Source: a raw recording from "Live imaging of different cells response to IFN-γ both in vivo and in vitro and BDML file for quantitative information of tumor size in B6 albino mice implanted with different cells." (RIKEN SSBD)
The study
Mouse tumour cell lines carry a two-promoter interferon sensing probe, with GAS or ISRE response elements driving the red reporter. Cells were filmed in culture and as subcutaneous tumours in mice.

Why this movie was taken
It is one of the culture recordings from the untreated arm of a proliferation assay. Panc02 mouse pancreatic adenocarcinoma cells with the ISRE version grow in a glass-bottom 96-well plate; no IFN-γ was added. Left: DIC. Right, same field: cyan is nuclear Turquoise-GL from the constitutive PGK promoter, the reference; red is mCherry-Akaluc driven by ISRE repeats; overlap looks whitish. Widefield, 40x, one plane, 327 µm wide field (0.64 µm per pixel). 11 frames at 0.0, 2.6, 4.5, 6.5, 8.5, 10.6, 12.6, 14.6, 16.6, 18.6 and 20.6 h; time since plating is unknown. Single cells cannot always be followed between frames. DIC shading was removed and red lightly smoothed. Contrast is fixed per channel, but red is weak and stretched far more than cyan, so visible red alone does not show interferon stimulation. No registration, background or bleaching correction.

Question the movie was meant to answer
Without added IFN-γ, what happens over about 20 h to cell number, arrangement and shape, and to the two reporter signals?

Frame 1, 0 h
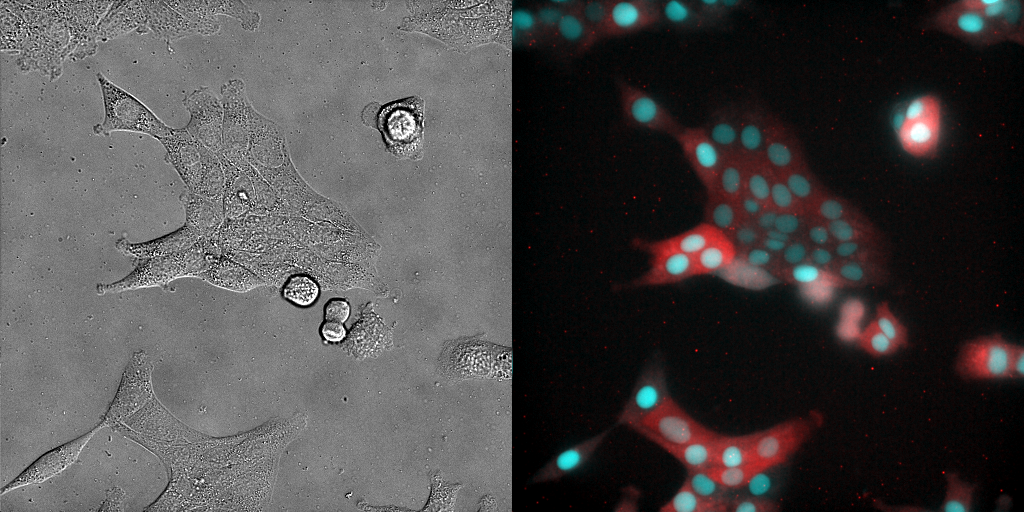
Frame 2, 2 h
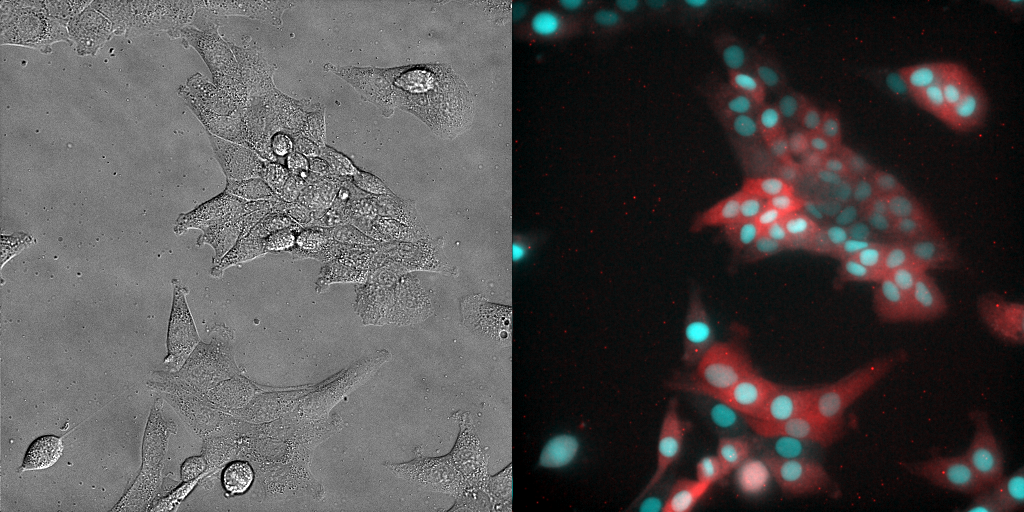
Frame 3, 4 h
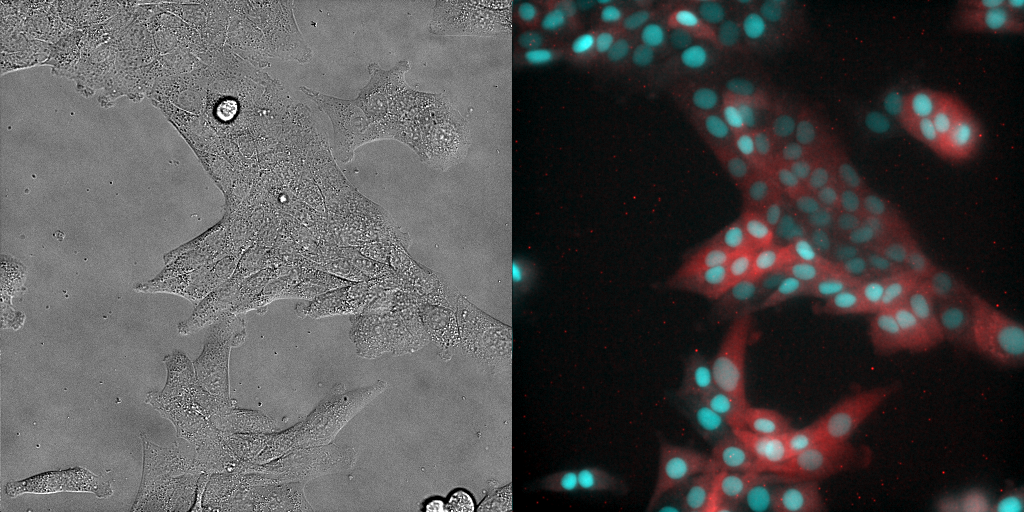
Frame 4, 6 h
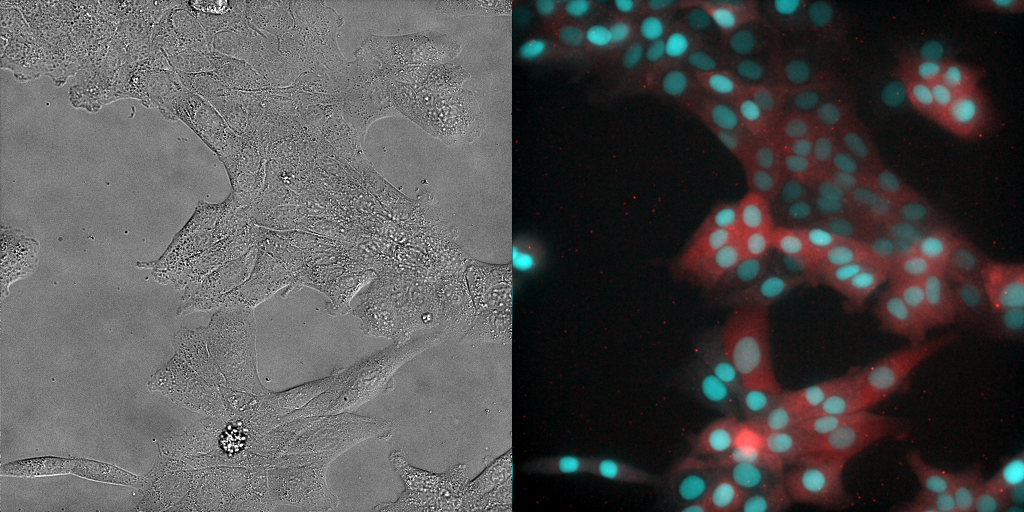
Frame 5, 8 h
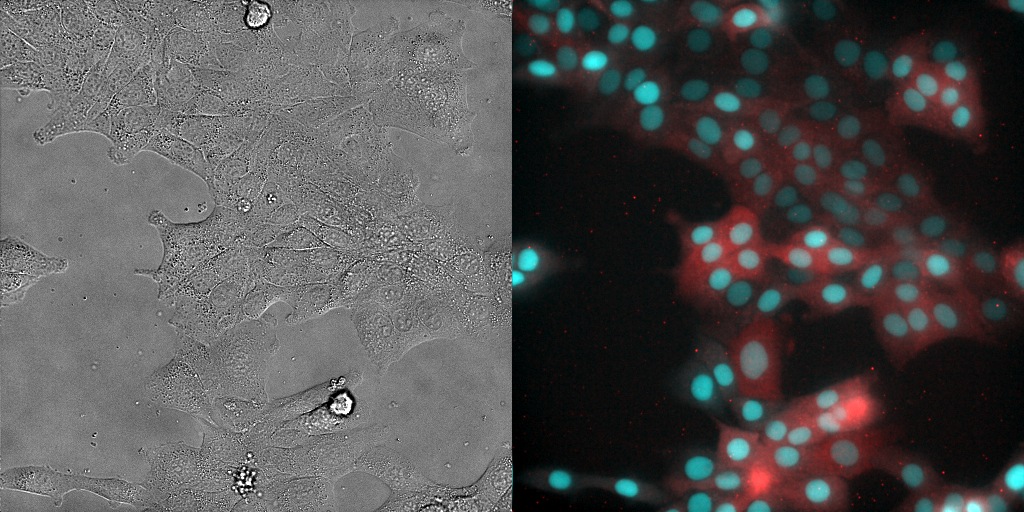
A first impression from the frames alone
The two reporters vary independently, in local groups of like cells. Seen: neighbours fall into several classes. Bridge and left-group cells have bright Turquoise and almost no mCherry, patch cells have both high, and main-island interior cells have weak Turquoise with moderate mCherry. Like cells lie together, and the bridge group stays mCherry-poor after its 14-16 h divisions. Knowledge: if both promoters sit on one integrated vector, copy number should move both reporters together; I cannot confirm the vector layout from the record. Inference: ISRE-specific silencing, integration context or different basal ISGF3/IRF levels set mCherry separately from PGK. mCherry-poor cells could then be blind to interferon or simply unstimulated, and an mCherry/Turquoise ratio would not remove clonal differences. Clumped or smaller-footprint cells could still contribute through thickness.

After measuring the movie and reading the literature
Reporter colour ratios differ between neighbouring cell patches
In one field of unstimulated mouse pancreatic cancer cells carrying a two-colour interferon sensor, two regions of cyan-bright cells stayed poor in red for about 10 hours beside equally cyan-bright, red-rich cells; the cause, possibly different DNA insertions in different cell families, was not tested.

The interferon sensor in these Panc02 cells pairs a response colour (red, ISRE) with a reference colour (cyan, PGK). The first reader said the two vary independently, in patches of like cells. The patches are real; independence is wrong, and the cause is untested: no movie offers lineages, clones, untransfected cells, 3D volume or interferon.

Over frames 6-11, red lay below the frame median in 42 of 44 left-group and 38 of 47 bridge observations, but in only 5 of 81 from the red patch and lower island, although most cells in all these regions are bright in cyan. Observations repeat across frames and regions were picked by eye. Red steps between contrasting neighbours are steep. The bridge region stays red-poor from 10 to 21 h, across its divisions, while its ratio creeps up; lineages were not followed.

Yet red and cyan correlate positively in all 33 movie frames, weakly here (0.20-0.45) and more tightly in s63 and s64 (0.51-0.82). Bright nuclei matched for cyan, size and spacing differ in red by a median of only 1.26-1.45-fold in this movie, with 7-25% of pairs above twofold. The uncoupled cells are a minority, and discrete classes were not stable.

Cell shape matters. Spread cells have lower ratios, and adjusting for spacing, size, territory and haze weakens the grouping, leaving it significant in 9 of 11 frames here, 10 of 11 in s63 and 11 of 11 in s64. Red summed over the footprint separates bridge from lower island at 19 and 21 h but not at 14 h, nor bridge from patch at 10 h, where few cells were available. Thickness is thus part of the story and cannot be closed as a rival.

The paper supplies what the record lacked: both cassettes in opposite directions on one piggyBac vector, drug selection, and cyan sorting described only for cells injected into mice. A mixed population growing as family patches, each with its own insertions, is the simplest account (about 65%, inferred). Heritable basal interferon differences remain possible but unsupported.

The authors state that the colours correlate linearly and that the reference compensates for integration site, plotting B16F10 flow cytometry. A population correlation and persistent local offsets can both hold. Uncoupling of two genes on one construct is known, as are site and vector-integrity effects. What is left is a caution for single-cell ratios with this sensor, seen in three untreated fields of one line.

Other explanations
1. Thickness, spreading and haze: clearly contributes; about 20% as main cause. For: in s62 the ratio falls with spacing (rho -0.46 to -0.54) and nuclear area (-0.28 to -0.43); grouping shrinks on adjustment; footprint-summed red failed to separate bridge from comparison at frames 6 and 8 and left from interior at frame 10. Against: 9 of 11 frames keep grouping after adjustment; bridge and patch nuclei at frame 6 are alike in area (396, 379) and Turquoise (105, 109) with threefold different ring red. Geometric adjustment is not a volume measurement.

2. Autofluorescence or offset floor in weak red: likely contributes to the dim interior, and may make up much of the red in red-poor cells. It cannot make groups with equal Turquoise differ twofold to threefold. Untestable without untransfected cells.

3. Heritable or local trans differences (basal ISGF3/IRF, type I interferon): about 10%. ISRE responds to type I interferon (paper). Steep red steps between neighbours argue against a diffusible cue, not against cell-autonomous tone.

4. Bleed-through or display artefact: under 5%. The brightest-cyan left group is among the least red.

5. ISRE-specific silencing or truncated vector: a sub-form of the best explanation, not separable here.

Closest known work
Nearest on the reporter: PMC10511040 (opened). Same sensor and Panc02 line; mCherry against Turquoise measured. Differs: linear correlation stated, B16F10 flow cytometry, no spatial patches.

Nearest on the phenomenon: PMC4859538 (opened, passages). Two fluorescent genes on one construct in mouse ES cells; some back-to-back EF1α designs gave "largely uncorrelated" normaliser and detector. Differs: bidirectional microRNA sensor, no interferon, no spatial analysis.

PMC6033903 (opened, passages): dual-fluorescence HIV vector; integration site and vector integrity alter one promoter's reactivation in cells kept by a constitutive marker; insulators added against promoter interference. Differs: lentiviral, human T cells.

PMC11127367 (opened, passages): piggyBac reporters in K562; local chromatin is associated with mean and noise. One reporter type, no reference pair.

PMC10777298 (opened, passages): barcoded piggyBac transgenes in CHO; activity differs by locus and promoter. One promoter per transgene.

PMC13307960 (abstract only): heritable TLR4-dependent expression in macrophage clones; a lead for the trans rival.

Left as new: only the spatial patchiness of this sensor's ratio in three untreated Panc02 fields.

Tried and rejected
- Full independence of the reporters: rejected, rho positive in 33 of 33 movie frames. Within bright cells of s62 rho is -0.33 to 0.26, which holds only inside that class. Removing low-ratio bright cells raises rho to 0.57-0.75, but that selection is partly circular.
- Discrete classes: not supported, mixture models gave 1-3 components.
- A fixed ratio cut-off across movies: dropped, because display contrast is not comparable; replaced by within-movie scoring.
- "Ratio below frame median" as class marker: not distinctive; 16 of 20 lower-island cells also qualify at frame 11. Red level was used instead.
- Measurement noise: nucleus and ring red agree at rho 0.90-0.97 in s62, so noise does not explain weak coupling.
- Neighbour blur: 30-60 px grouping persists in s62; unadjusted ratio grouping is at or near null in several s63 and s64 frames, though adjusted red grouping is significant in 10 and 11 of 11.
- Data handling: file contrast, 8-bit clipping (at most 0.24% of pixels), gamma, light red smoothing and single-plane widefield summing could change slopes, floor and correlation strength, and haze could create part of the interior class. They are unlikely to produce red-rich and red-poor groups with similar cyan in one frame. The 327 µm field is an excerpt: with few families per field, correlation depends on which are included.
- Searches found no direct match for this sensor fault.

